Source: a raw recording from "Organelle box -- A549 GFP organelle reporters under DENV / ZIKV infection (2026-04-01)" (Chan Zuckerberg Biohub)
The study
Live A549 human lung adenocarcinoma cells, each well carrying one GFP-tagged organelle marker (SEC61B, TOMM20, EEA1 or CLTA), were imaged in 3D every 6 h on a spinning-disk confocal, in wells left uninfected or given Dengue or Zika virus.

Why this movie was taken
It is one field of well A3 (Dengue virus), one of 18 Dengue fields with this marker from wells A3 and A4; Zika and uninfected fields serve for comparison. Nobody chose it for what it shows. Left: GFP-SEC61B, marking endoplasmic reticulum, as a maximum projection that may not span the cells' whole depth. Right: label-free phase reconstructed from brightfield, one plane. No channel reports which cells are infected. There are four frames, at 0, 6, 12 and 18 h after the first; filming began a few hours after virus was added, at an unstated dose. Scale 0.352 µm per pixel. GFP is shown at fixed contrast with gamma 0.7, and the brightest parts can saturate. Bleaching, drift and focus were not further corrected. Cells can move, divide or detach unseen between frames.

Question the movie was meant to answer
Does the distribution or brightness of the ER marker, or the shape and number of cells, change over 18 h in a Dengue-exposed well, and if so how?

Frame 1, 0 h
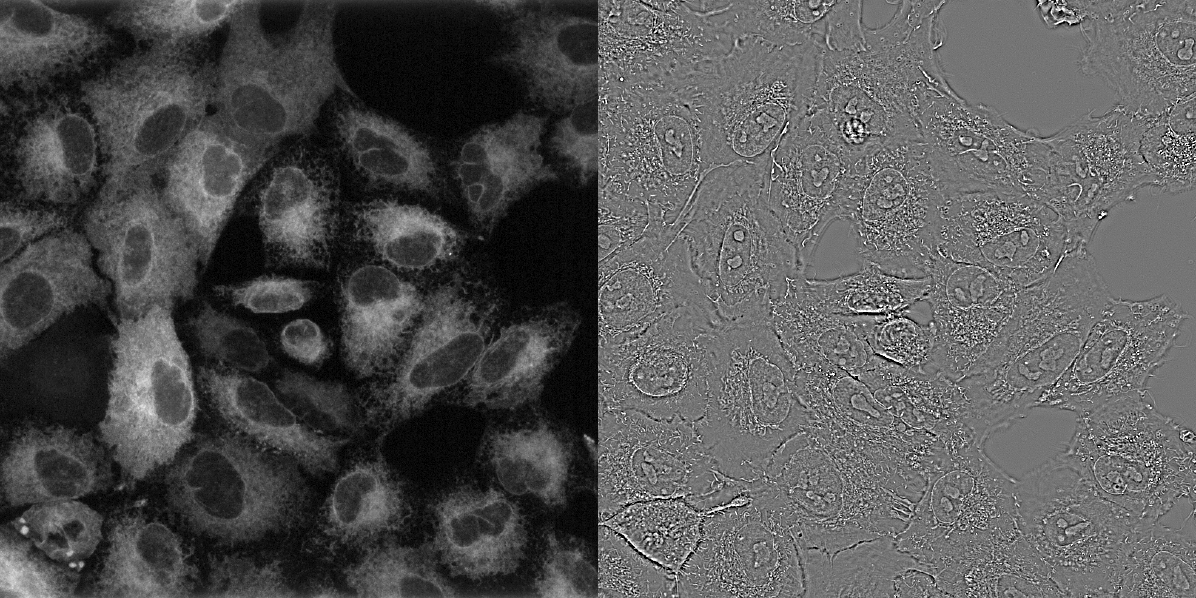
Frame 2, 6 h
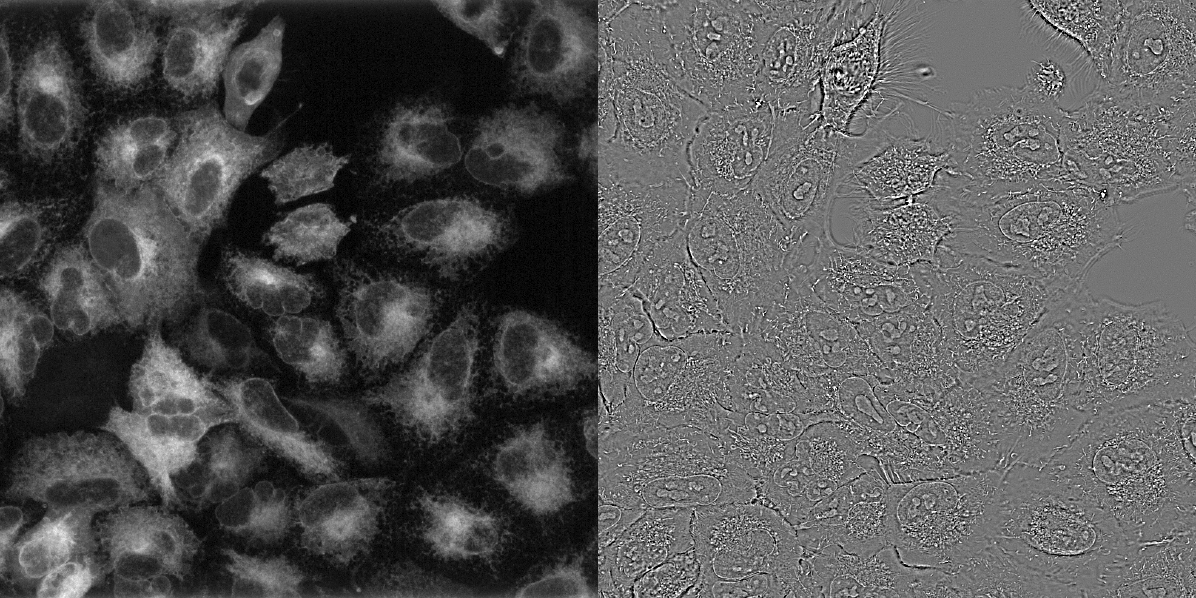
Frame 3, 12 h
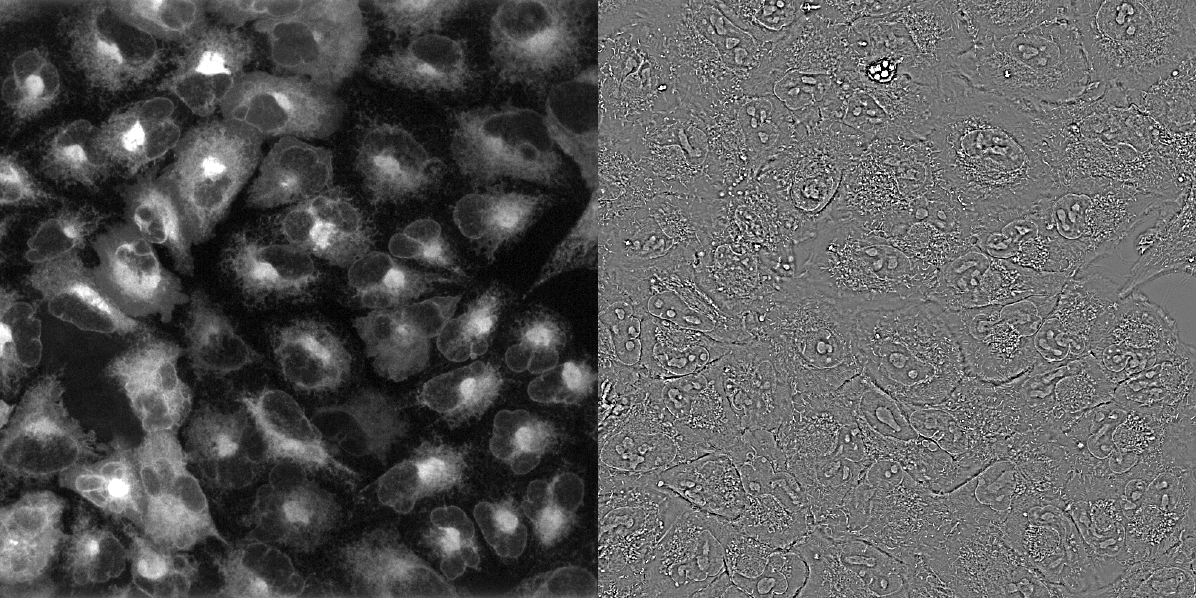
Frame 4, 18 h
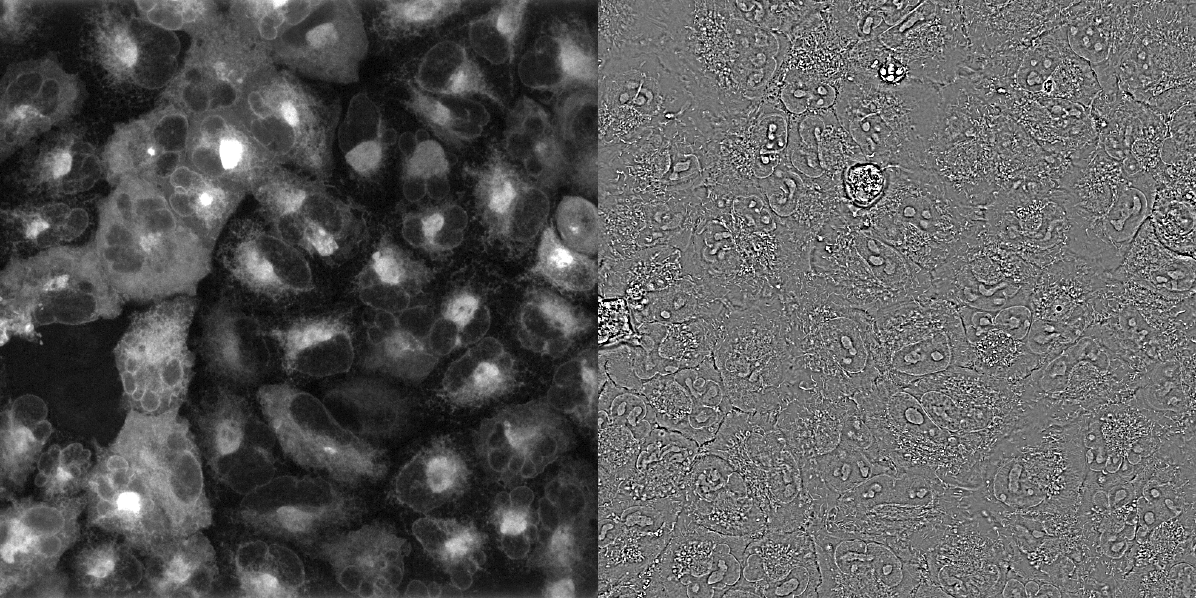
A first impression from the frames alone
ER masses appear in many cells within one 6 h window, then plateau. Seen: between 6 and 12 h many cells, large and small, gain a compact, very bright SEC61B body on one side of the nucleus. About as many are present at 18 h, while peripheral tubules persist in many cells. The near-synchronous onset suggests a shared clock, such as one infection wave. The plateau suggests a limited structure, or that the susceptible cells have already responded. Known: flaviviruses concentrate modified ER near the nucleus, and uninfected fields with this marker form few or none. Inference: a viral compartment, perhaps exaggerated by the marker. Infection is not reported cell by cell, and saturation could hide later brightening.

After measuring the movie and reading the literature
Dengue-exposed cells gather ER into masses beside nuclei
In a Dengue-exposed well of lung cells, the share of cells with a bright lump of internal membrane beside the nucleus rose from about one third to about three quarters in six hours, which looks like the viral replication compartments already described for this virus family.

What is missing comes first: no channel shows virus, viral RNA or viral protein, so the viral nature of these bodies is inferred. Inactivated-virus wells, inhibitors, 3D volumes and finer sampling were not available.

At 0 h GFP-SEC61B is an ordinary ER network. By 12 h many cells have a compact bright body on one side of the nucleus, often in a nuclear notch. Scored cell by cell, 11 of 34 cells pass the cut at 6 h, 36 of 47 at 12 h and 32 of 49 at 18 h. Among uninfected cells it is 5 of 26 and 1 of 31 in A1, and 4 of 25 in A2. Cells were placed by hand and not blind. An automatic count of bright cores gives 4, 16, 42 and 40 per field, and the rise remains per labelled area.

It repeats in both other Dengue fields opened, from A4 and A3: 3, 18, 40, 40 and 12, 19, 37, 46. Two uninfected fields stay at 2-7. That is three Dengue fields but two wells. Crowding, focus, repeated frames and saturation do not account for it. The maximum projection hides depth and could exaggerate compactness, but every condition shares it.

Several results narrow the first reading. Onset is graded: a third of cells pass at 6 h, and two A4 cells already have small rings. The plateau is loose: the share falls from 77 to 65% here, while the count rises in the other A3 field. Six-hour sampling cannot test a shared clock. Detector hits in uninfected cells show it is not perfectly specific. The Zika field has few masses (2, 9, 5, 12), though Zika makes one-sided clusters in most infected A549 cells in one study; dose or infected fraction is unknown.

From 6 to 18 h the mean and median labelled signal change little while masses hold 10-13% of field GFP. Existing ER is therefore probably gathered more than increased, an inference from projections.

The best explanation is the known flavivirus replication compartment. The nearest paper opened, PMC10754076, filmed an ER marker in Zika-infected HeLa cells, showed perinuclear compartments with viral proteins and double-stranded RNA, counted their rapid rise from 16 hpi, and states that Dengue behaves alike. Dengue-infected U2OS cells brighten in perinuclear ER over 20 h. Rings seen here resemble a toroidal Zika compartment around the centrosome. An aggresome-like response may contribute.

The record reports no result and no paper was found. The observation is solid for these fields and ordinary in kind. What remains new is only the time course in live A549 cells, and its synchrony and plateau are weakly supported.

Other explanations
1. Aggresome-like clustering of misfolded protein and modified ER at the centrosome, following infection: ~35% as a contributor, not exclusive. WNV and ZIKV do this in A549. Needs vimentin/HDAC6 stain; not testable here.
2. GFP-SEC61B artefact (organised smooth ER from overexpression): ~5% as sole cause, since uninfected cells with the marker form no compact masses by eye; tag exaggeration in infected cells ~25%. Needs endogenous ER stain.
3. Crowding or time in culture: ~4%. Uninfected A1 at 18 h (labelled area 0.84) exceeds main at 12 h (0.79) yet has 1/31 cells >30; the Zika field is at 0.93. Against this dismissal: Dengue cells look smaller and more crowded, so darker surroundings could raise the contrast; the plain brightness cut still separates conditions.
4. Projection, focus, drift, display: ~2%. A maximum projection keeps the brightest plane, so it can hide depth and make overlapping ER look compact, but all conditions share it. Main fine texture fell 0.161 to 0.140 while uninfected stayed ~0.16-0.17: possibly the masses or slight focus loss. Blur would not make compact bright bodies.
5. General ER stress without replication compartments: ~5%. Thapsigargin did not remodel ER this way in two papers.
6. Well or batch difference: ~5%, only two wells per condition.

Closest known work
Nearest, PMC10754076 (opened): live superresolution imaging of an ER marker; flavivirus concentrates ER into large bright perinuclear compartments with NS proteins and dsRNA. Share of cells with them rises rapidly from 16 hpi, >80% by 32 hpi; DENV stated similar (Figs 1F, 1K, 2A, S2B-E by text/caption). Same: structure, place, population rise. Differs: mostly ZIKV, HeLa, another marker. Left as new: only the time course in living A549 with Dengue and GFP-SEC61B.
PMC9640912 (opened): live DENV in U2OS; perinuclear ER intensity rises over 20 h, mock does not; reporter onset ~8 hpi, half maximum ~14 hpi. Differs: intensity, not compact masses.
PMC3366941 (opened): fixed DENV-2 cells, enlarged rearranged ER with NS3 at 12 hpi, absent in mock, needs viral protein synthesis.
PMC13288479 (opened): A549, WNV/ZIKV; one-sided replication vesicle clusters with modified ER at the MTOC, in ~16% of WNV-infected cells at 16 hpi, ~65% at 24, ~80% at 40. Same cell line; different virus, fixed stains.
PMC13517270 (opened): toroidal ZIKV compartment around the centrosome, recruits ER.
PMC7708840 (opened): Sec61β-GFP in ZIKV-infected U87 cells; dense crescent overlapping dsRNA; one fixed time.
PMC10766649 (abstract only): nuclear membrane-cytoskeleton link in flavivirus compartments.

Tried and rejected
- Relative threshold over local median marked ordinary perinuclear ER and cell edges in all conditions and did not separate them at low cuts; replaced by the core-minus-ring count.
- A per-cell count was added for the main field at 6, 12 and 18 h and for three uninfected frames; cells were placed by hand, not blind, and it was not done for the other Dengue or Zika fields.
- Crowding, focus, saturation, duplicate frames and drift as sole causes. Global shifts are small in the main field; two large values in other movies (88 and 201 px) are probably failed registrations, not checked.
- Phase panel: no separate dense body seen at the masses (by eye), which neither supports nor excludes the reading.
- Nuclear lobulation seems more common in Dengue fields but is present in all; not measured.
- Not done: tracking, 3D volume, infected-cell fraction, unopened fields.

